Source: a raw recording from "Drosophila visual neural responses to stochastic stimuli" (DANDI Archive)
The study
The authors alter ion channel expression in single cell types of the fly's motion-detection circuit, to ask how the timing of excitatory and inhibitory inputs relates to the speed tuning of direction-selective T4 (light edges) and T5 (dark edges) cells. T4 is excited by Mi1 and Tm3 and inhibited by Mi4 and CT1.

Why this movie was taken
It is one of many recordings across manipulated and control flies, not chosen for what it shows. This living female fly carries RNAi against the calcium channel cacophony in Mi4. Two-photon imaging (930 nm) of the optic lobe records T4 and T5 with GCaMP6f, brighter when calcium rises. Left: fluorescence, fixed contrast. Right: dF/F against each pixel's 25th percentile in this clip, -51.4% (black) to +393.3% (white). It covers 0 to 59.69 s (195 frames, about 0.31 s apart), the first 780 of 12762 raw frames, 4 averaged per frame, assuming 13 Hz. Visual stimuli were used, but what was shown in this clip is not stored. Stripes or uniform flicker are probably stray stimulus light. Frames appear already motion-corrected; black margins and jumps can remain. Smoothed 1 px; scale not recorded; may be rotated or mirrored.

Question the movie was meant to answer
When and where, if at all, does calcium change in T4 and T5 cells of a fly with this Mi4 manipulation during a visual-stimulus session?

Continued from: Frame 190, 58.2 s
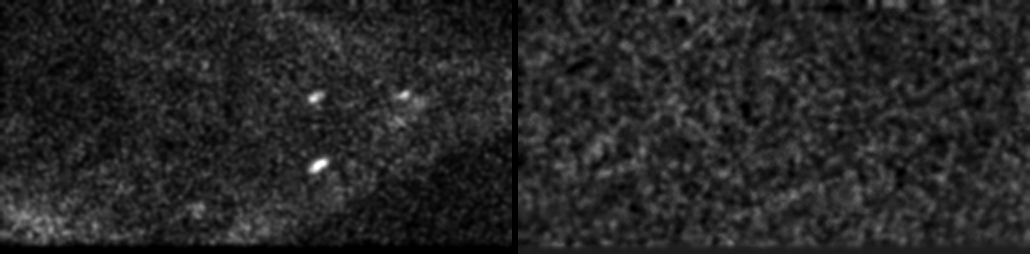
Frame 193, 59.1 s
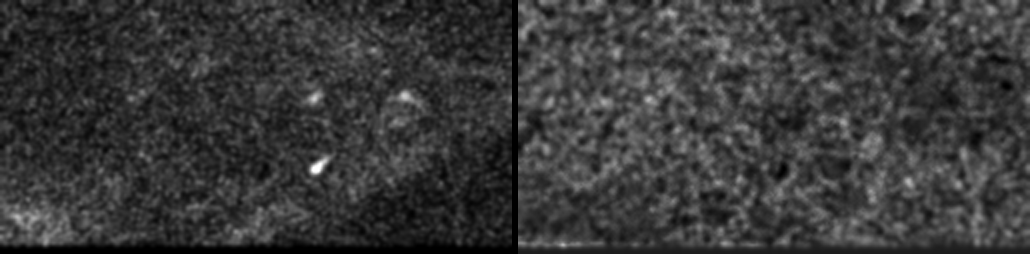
T4 and T5 show no strong group of processes rising together, while the broad dF/F lift grows from 58.2 to 59.1 s. It now reaches most of the neuropil and the dim tissue beyond its edge, and stays weak over the bright lower border and persistent spots, so stray light is likelier than shared calcium entry for the lift as a whole. One part may be different: the strip of neuropil along the oblique edge starts to stand slightly above the dim tissue beside it from about 58.5 s. A similarly faint rise there accompanied the start of the first lift, near 10 s, so a weak early reply to the changing light is possible.

The pinpoint focus at 58.8 s lasts one frame and recruits no neighbours, so it is probably noise. The pair near the edge changes shape and the tissue margin shifts slightly, which suggests small movement rather than depolarization.

The lack of a strong response does not contradict a repeating cycle: in the first episode the clear inward response began a little over two seconds after the lift started, and a similar delay here would fall at about the end of the clip. Mi4's effect on timing remains untested.

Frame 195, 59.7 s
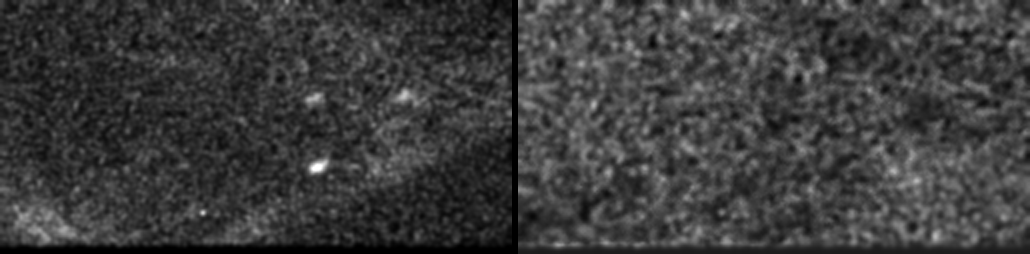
T4 and T5 end the clip without a strong local response, while the broad dF/F lift persists and stands out in the dim tissue beyond the neuropil edge. That pattern still fits stray stimulus light better than calcium entering labelled processes. The strip of neuropil along the oblique edge stays slightly brighter than the tissue beside it through 59.7 s. It is a candidate for an early reply, although the tissue margin also shifts. The pinpoint fleck near the lower border at 59.7 s lasts one frame and is probably noise.

Over the minute, local groups of T4 and/or T5 processes raised calcium in four episodes, near 12, 24, 34 and 47 s, most sites for about a second, with long rests between. Successive sites fit moving edges, twice inward and twice outward. The first and third episodes came as stray light rose and the second and fourth as it fell. The oblique border fired only with rising light and the far deep patch only with falling light. T4 dendrites in the medulla and T5 dendrites in the lobula (PMC6338461) could explain that split. These cells therefore remain excitable with Mi4 manipulated; whether their timing or speed tuning changed needs cell identity, the stimulus record and control flies.

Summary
T4 and T5 compute motion direction from differently timed inputs. In T4, Mi1 and Tm3 excite while Mi4 and CT1 inhibit. Cacophony knockdown probably weakens or retimes Mi4's inhibition; T5 lacks that direct Mi4 input.

Labelled processes were nearly quiet until 10.8 s, apart from weak local changes in the first second and near 9 to 10 s. Local groups then raised calcium in four episodes: 10.8 to 14.5 s, 23.1 to 26.2 s, 33.2 to 35.7 s and 45.5 to 48.9 s. Most sites were active for about a second, though part of the oblique border lasted about two and one deep site stayed weakly raised for about four. The first two episodes ran from the lower border inward and the last two outward, as edges crossing a retinotopic map could cause. A tissue shift near 47.4 s distorted some late signals.

Broad dF/F lifts, at about 9 to 25 s, 33.5 to 50 s and from 57.5 s, reached dim tissue beyond the neuropil. They are probably stray stimulus light. Episodes 1 and 3 fell within the rises, 2 and 4 within the falls. Only a faint strip along the oblique edge brightened with the last lift before the clip ended.

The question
The movie answers when and where. Calcium rises locally inside the neuropil, along its lower border and in a far deep patch, in four brief episodes. The clearest evidence is the inward sweep from 10.8 to 13.5 s, the sequence at 23.1 to 24.9 s, the deep foci and later processes at 33.5 to 35.1 s, and the sequence from 46.2 to 47.7 s. Frames such as 20.3 s and 32.6 s show rest, with and without stray light.

Two genetic-control recordings from the same dataset also peak near 12, 24, 34.5 and 47 s, and one other Mi4 knockdown fly near 13, 25, 34 and 46 s. The episodes are therefore probably driven by a shared stimulus and are not spontaneous events caused by the knockdown. Planes differ between flies, so these recordings do not show whether Mi4 knockdown changed the size, duration or speed tuning of responses. The movie cannot firmly assign responses to T4 or T5.

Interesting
1. Response order reverses between the first and last pairs of episodes, inside the neuropil and, for episodes 1 and 3, along the oblique border. The same two deep foci come last in the first episode and first in the third. Edges sweeping in opposite directions would do this. Confidence is high for the reversal and moderate for the cause. Test it with stimulus records, receptive-field maps and layer identity.

2. The oblique border responded only while stray light rose, and the far deep patch only while it fell. Light edges exciting T4 dendrites in the medulla and dark edges exciting T5 dendrites in the lobula would explain this (dendrite layers: PMC6338461; edge preference: PMC5582866). The light was half risen before the first response but not until after the third, as expected if the edge came back the other way. Confidence is high for the selectivity within this clip and moderate for the T4/T5 reading. Test it with stimulus logs and separate T4 and T5 driver lines.

3. A few compact spots stay bright between and during responses, with little positive dF/F. They could be processes with high resting calcium, dense indicator or autofluorescence. Confidence is high that they persist and low about their identity. Test it with a calcium-insensitive co-label, flies lacking GCaMP and depth stacks, then compare resting calcium with control flies.

